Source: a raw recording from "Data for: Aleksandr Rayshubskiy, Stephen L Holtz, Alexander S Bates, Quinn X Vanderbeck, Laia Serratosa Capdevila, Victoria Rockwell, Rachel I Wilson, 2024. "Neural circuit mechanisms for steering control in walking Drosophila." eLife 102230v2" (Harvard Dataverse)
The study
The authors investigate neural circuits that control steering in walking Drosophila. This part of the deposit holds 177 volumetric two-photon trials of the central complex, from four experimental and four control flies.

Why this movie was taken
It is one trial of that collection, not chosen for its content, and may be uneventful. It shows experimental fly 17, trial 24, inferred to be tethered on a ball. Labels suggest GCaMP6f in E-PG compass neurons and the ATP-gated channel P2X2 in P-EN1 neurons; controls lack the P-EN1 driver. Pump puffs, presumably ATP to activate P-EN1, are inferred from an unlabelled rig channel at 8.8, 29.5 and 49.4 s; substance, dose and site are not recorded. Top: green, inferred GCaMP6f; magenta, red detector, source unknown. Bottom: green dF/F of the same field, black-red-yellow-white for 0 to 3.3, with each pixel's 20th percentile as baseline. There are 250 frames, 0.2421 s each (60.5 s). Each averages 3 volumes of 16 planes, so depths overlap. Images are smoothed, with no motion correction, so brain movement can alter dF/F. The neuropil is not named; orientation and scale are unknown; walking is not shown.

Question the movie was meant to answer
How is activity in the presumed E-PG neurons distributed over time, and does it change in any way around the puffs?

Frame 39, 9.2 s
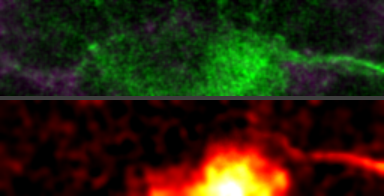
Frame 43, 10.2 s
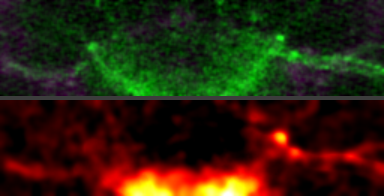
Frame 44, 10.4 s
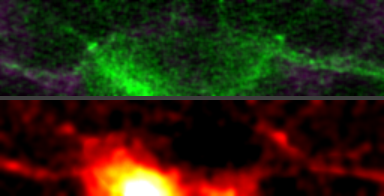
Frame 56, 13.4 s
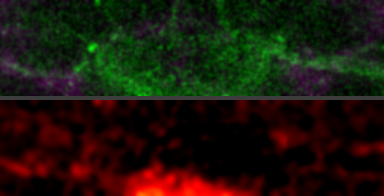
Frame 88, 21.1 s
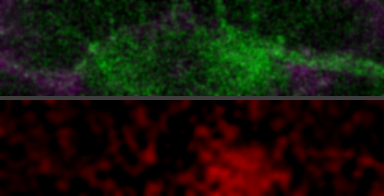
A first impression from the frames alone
All three puffs recruit the same lower-edge E-PG territory. Frames: after each inferred puff (8.8, 29.5, 49.4 s) calcium rises strongly at the lower edge of the first half and goes beyond the display range (9.2 to 9.7 s, 30.1 to 30.9 s, 50.1 to 50.8 s), whereas spontaneous bouts peak higher up. The bump, or its last position, was near the same upper site before each puff. This trial therefore cannot separate two mechanisms. Established: P-ENs project to ellipsoid body sectors offset from their bridge input, so activating them could shift a bump by an amount relative to where it was. A local puff could instead always excite the same P-EN1 cells and create activity at a fixed place. Inference: distinguishing fixed landing site from fixed offset would show whether the puff rotates the compass or overwrites it. Unpaired behaviour and mechanical effects remain possible.

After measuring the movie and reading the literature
Brain-compass puffs land on one fixed spot
In two flies, all ten puffs meant to activate compass-shifting neurons were followed within about a second by compass activity at the same place on the ring, which the source paper already describes, although only one puff began from a clearly different place and so tested a fixed landing spot against a fixed shift.

E-PG neurons form a ring-shaped compass whose single patch of activity, or bump, marks heading. P-EN1 neurons normally push it round as the fly turns. The first reader noted that three presumed ATP puffs lit the same lower-edge territory, and asked whether a puff shifts the bump by a set angle or sends it to a set place.

The decisive test, many puffs from many starting positions, could not be run here. Only one puff began somewhere clearly different.

The observation holds for 3 of 3 puffs. Lower-right activity rose from about 0.2 to 3.5-4.5, half-rising in 0.3-0.5 s; otherwise it never passed 1.13. Movement and red-channel changes were small. The ring is cut off below, which can displace angles by up to about 16 degrees, and frames average depths and 0.24 s, so a fast sweep could look like a jump. Averaging cannot create the rise itself.

The reader was right that this trial cannot separate the mechanisms: starts were 55-66 degrees, and a fixed shift predicts its landings as well as a fixed site. Across three movies and two flies, 10 of 10 puffs landed in the same or adjacent sector. In fly 19, trial 26, starts of 165, 157, 172 and 65 degrees landed at -37, -30, -30 and -37. The fixed-shift prediction misses the last by 86-121 degrees, the fixed-site prediction by 5. That puff's starting bump was faint and the movie ends soon after. Fly 17, trial 34 repeats the landing but had no coherent starting bump, so it does not discriminate. Fly 22 was uninformative.

Some results count against a simple reading. In fly 19 the bump visited the same region without a puff, as strongly as after some puffs, and it was already fading before two of them. In the one control movie, 4 of 9 puffs were followed by activity near that sector, and one timing test gave P = 0.029 before correction. Control delays and landings scattered, and the authors report that control jumps are rare and probably coincidental.

The source paper settles the ordinary reading. ATP was puffed into the protocerebral bridge, the bump 'tended to jump to the same location in every trial' within an experiment, and puffs were timed to make jumps large. Repeated excitation of the same P-EN1 cells is the natural cause, but it is inferred. The response is real and already in print.

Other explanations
1. Fixed shift relative to the starting place. For: the main movie fits it at least as well; P-EN anatomy is offset (established). Against: the fourth fly19 puff, missed by 86-121 deg, and the paper's same-location statement. About 10%.
2. Sensory, mechanical or behavioural response to the puff, without P-EN1. For: control fly01 has 4 of 9 puffs followed by activity near the same image sector; mean lower-right rise 1.08, circular-shift P = 0.029 uncorrected; bout onsets within 2 s of puffs 6 of 8 against 2.5 expected, P = 0.09, within 1 s 4 of 8, P = 0.08. Against: control peaks 0.27-2.09 against 3.5-4.7 in fly17 (but overlapping fly19, 1.34-2.51); half-rise scatters from -0.06 to 1.85 s; landing resultant 0.58; the paper finds jumps rare in controls. About 8% as main cause; a contribution is not excluded.
3. Movement, dye, or field clipping. Red-channel shift was small; the red step was small; the lateral tract lights as well. Clipping can bunch angles by up to about 16 deg but cannot move 165 deg to -37. About 2%.

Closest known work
PMC12279373 (opened): the source and nearest; same preparation, same result in words. What my measurements add is only a small numerical check, 10 puffs in 2 flies with one discriminating puff.
PMC5440168, Turner-Evans et al. 2017 (passages opened): functional connectivity from optogenetically activated P-ENs to E-PGs imaged in the gall, in dissected brains. Same coupling; differs in having no bump landing position in the passages read.
PMC6150698 (not opened; abstract): functional connectome of the central complex.
Green et al. 2017 and 2019: could not be opened by the ids tried. The source cites Green 2019 for method and jump.

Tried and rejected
Drift and dye: too small. Display saturation: affects peak colour only. Clipped ring, simulated: up to about 16 deg bias. My earlier use of fly17_trial34 as evidence against a fixed shift is withdrawn: its starting bumps are not coherent. My earlier claim of a jump without a sweep is narrowed to the upper arc in fly19; the lower arc is out of field and 0.24 s averaging could hide a fast sweep. fly22_trial19: rise 0.44 where activity already was, circular-shift P = 0.009, not counted. fly19_trial11, no puff: region reaches 1.46. Only one control with logged puffs was offered and opened. Literature searches found no dedicated landing-site study.

